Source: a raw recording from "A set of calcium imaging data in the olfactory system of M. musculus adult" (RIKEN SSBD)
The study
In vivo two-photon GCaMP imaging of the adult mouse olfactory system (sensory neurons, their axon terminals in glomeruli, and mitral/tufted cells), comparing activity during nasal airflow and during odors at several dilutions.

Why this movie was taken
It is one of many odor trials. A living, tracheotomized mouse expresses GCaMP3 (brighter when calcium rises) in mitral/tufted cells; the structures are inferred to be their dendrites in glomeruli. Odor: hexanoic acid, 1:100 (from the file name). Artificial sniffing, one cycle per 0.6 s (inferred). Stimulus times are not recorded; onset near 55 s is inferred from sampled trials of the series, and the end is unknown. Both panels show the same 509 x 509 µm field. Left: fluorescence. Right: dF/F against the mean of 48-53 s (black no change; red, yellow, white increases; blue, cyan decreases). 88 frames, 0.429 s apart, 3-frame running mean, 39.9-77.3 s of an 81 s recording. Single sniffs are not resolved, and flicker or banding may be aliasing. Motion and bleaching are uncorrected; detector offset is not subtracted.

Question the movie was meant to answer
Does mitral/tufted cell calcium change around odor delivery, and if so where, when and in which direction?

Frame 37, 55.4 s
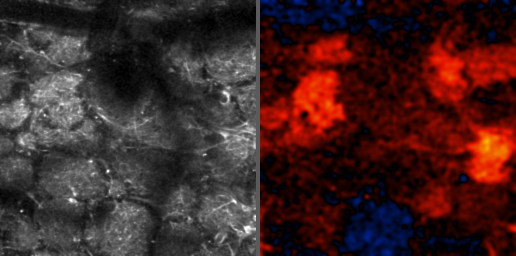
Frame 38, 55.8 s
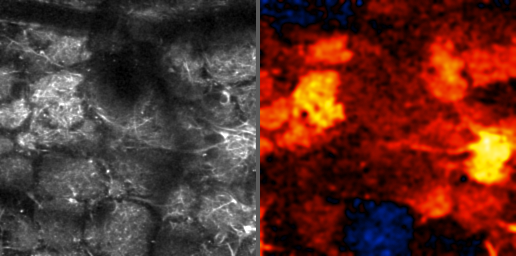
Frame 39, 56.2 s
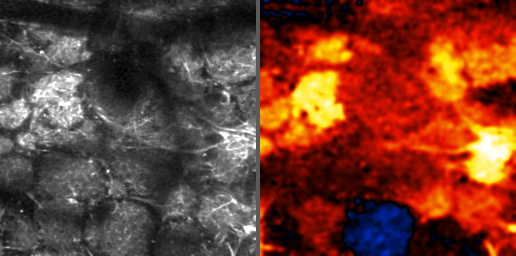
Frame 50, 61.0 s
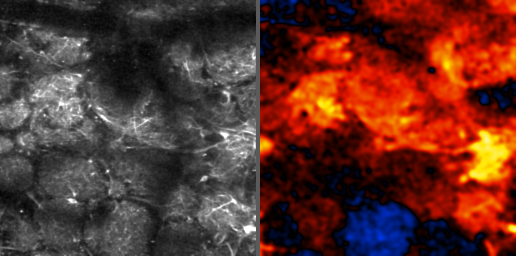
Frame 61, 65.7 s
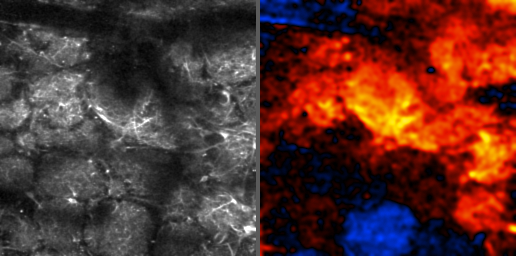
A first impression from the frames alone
One domain keeps gaining calcium while its neighbours decline, then outlasts most of them. Seen: this domain rises with the others at 55.4-56.7 s, keeps building to about 64.8 s while the mottled and strongest glomeruli fade, loses only part of its signal at the shutdown, and is still clearly raised at 77.3 s inside a sharp border. Earlier notes: two repeat trials of this field show it peaking with its neighbours, so the slow build belongs to this trial. Inference: input may recruit slowly building local excitation (external tufted cells, glutamate spillover), or inhibition may be released, in a state-dependent way. Slow indicator decay alone cannot explain continued growth.

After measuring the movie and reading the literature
One smell-map unit builds up and lingers once
In one of three odor trials with the same label, the output-cell dendrites of one patch of the mouse smell map started weakly, kept gaining calcium while neighbours faded, and stayed raised about ten seconds after most other responses ended, whereas in the other two trials the same patch rose and fell with its neighbours.

A glomerulus is where sensory axons carrying one receptor meet the dendrites of a small set of mitral and tufted cells. During long odors its output usually jumps and then adapts. In 1 of 3 trials of this field, one glomerulus-sized domain did something else. No sensory input, inhibition, brain state or odor trace was recorded, so the cause is untested; what follows separates the event from its explanation.

Seen: the domain starts at about half its usual amplitude (0.49 against 1.06 and 0.88), climbs to 0.82 at 64.8 s while the mottled and strongest glomeruli fall below half of their peaks, loses only 28% when other responses shut down near 67.5 s, and is still raised ten seconds later. The growing region is one bounded patch, 139-158 um across; all 16 growing tiles of the main trial lie in it. In trials 5 and 6 the same pixels peak at about 57 s, decline, and return to or below baseline. Drift, focus, bleaching, saturation, frame repetition, running mean and aliasing do not produce this. Lingering as such is ordinary here: the upper-right glomerulus does it in all three trials.

Inferred: the main neighbours start near normally, so a weak odor pulse is unlikely. Fine dendritic texture suggests largely the same processes are active as in ordinary responses (partial r about 0.8). After odor the domain's sniff-rate component shifts by about 150 degrees relative to other regions, which fits poorly with simple leftover odor; but the signal is only 1.4 times the noise ceiling and absolute phase is not determined. I favour a slowly recruited, partly self-sustaining state within one glomerulus (about 48%) over altered sensory input or stimulus history (about 30%) and released inhibition or brain state (about 14%). Against my reading: the lower-right glomerulus, upper-right processes and a suppressed glomerulus also behave differently in this trial, and growth within the domain is uneven.

Known: PMC8059884 reports slow facilitating and prolonged glomerular glutamate and calcium signals beside adapting ones, hexanoic acid included, but as consistent across repeats. PMC4219419 shows slowly rising mitral cells in 15 s odors, and PMC4254087 shows odor-triggered, state-dependent long mitral bursts. Left as new is the change of mode of one domain between repeats, seen once. The source paper and the classic persistent-discharge papers could not be read. The deciding test is paired imaging of sensory terminals and mitral/tufted dendrites here over many repeats, with a recorded odor trace.

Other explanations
1. Changed sensory input to this receptor (about 30%): lingering or slowly rising odor, mucosal access, adaptation history, or a different concentration in trial 4.
For: stimulus unrecorded; other trial-4 differences: lower-right glomerulus 0.46 at 60-62 s against 0.15 and 0.04; upRs still 0.22 at 75-78 s against -0.07 and -0.21; suppressed glomerulus -0.10 at 68.5-70 s against 0.00 and -0.01.
Against: the most strongly driven glomeruli start normally and shut off fully, and the relative sniff-phase shift. A receptor most sensitive at low dose could still do this, and low dose can delay phase.

2. Released lateral or presynaptic inhibition, or a brain-state change (about 14%).
For: early response reduced, growing as neighbours fade.
Against: in trials 5 and 6 equally active neighbours coexist with a prompt response here. No state measure; not separable from the leading account.

3. Focus step, motion or vessel-shadow change (about 3%).
For: domain lies next to a dark shadow, where dF/F is inflated.
Against: shifts under 0.5 px, stable landmarks, growth in absolute fluorescence (F 0.19 to 0.35), sharp border, onset and partial drop at the common times.

4. Indicator decay, bleaching, saturation, sniff aliasing, running mean or display scaling (about 1%). See artefact checks; neighbours with the same indicator fall within about 1-2 s.

5. Glial or diffuse out-of-focus signal (about 4%). Dendritic texture argues against it.

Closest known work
Nearest opened: PMC8059884. Glutamate onto mitral/tufted dendrites, with matched calcium, shows slow facilitating rises (hexanoic acid is one example), prolonged returns after odor, and slowly increasing responses in weakly responding glomeruli beside adapting strong ones; external-tufted entrainment is proposed. Same: glomerular ramp beside adapting neighbours. Differs: 2-4 s odors, and patterns reported as consistent over repeats. What is left as new: one domain changing mode in 1 of 3 repeats while neighbours keep theirs.

PMC4219419 (opened): in 15 s odors many mitral cells rise slowly or keep increasing, tufted cells adapt. Single cells.

PMC4254087 (opened): rat mitral cells fire in long bursts (often over 100 s); odor during silence can trigger a prolonged burst, so responses depend on burst state. Single units, asynchronous between neighbours.

PMC12044044 and PMC5776129 (opened): tufted-to-mitral excitation and long-lasting depolarization, about 1-1.5 s events in vitro.

PMC3610170 (opened): trial variability in awake mice is largely shared across glomeruli; here it is local.

PMC5719977 and PMC3578271 (opened): adaptation to long odor; mostly reliable juxtaglomerular responses.

Not opened (seen in reference lists): Matsumoto 2009, odor-induced persistent discharge of mitral cells; Patterson 2013, odor afterimage. By title the closest precedents for persistence; they may reduce the novelty further.

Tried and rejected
- Motion/focus: two-area registration and landmark texture; no step.
- Bleaching or baseline difference: domain F0 equal across trials.
- Saturation and repeated frames: negligible.
- Global trial-4 change: tile comparison shows concentration in the domain, with smaller differences elsewhere.
- Aliasing: sniff alias near 0.66 Hz in every trial, too fast for the ramp. The 3-frame mean attenuates but cannot invert it (calculation).
- Phase: my first estimate (168 +/- 13 deg) was over-precise. Varying frequency, detrending and window leaves only the relative shift (about 150 deg), at low signal.
- Texture: my first correlations of 0.96 partly reflected resting brightness; reduced to about 0.8 after removing it.
- Simple residual odor: weakened, not excluded.
- Ten searches found no report of a one-domain, one-trial switch.

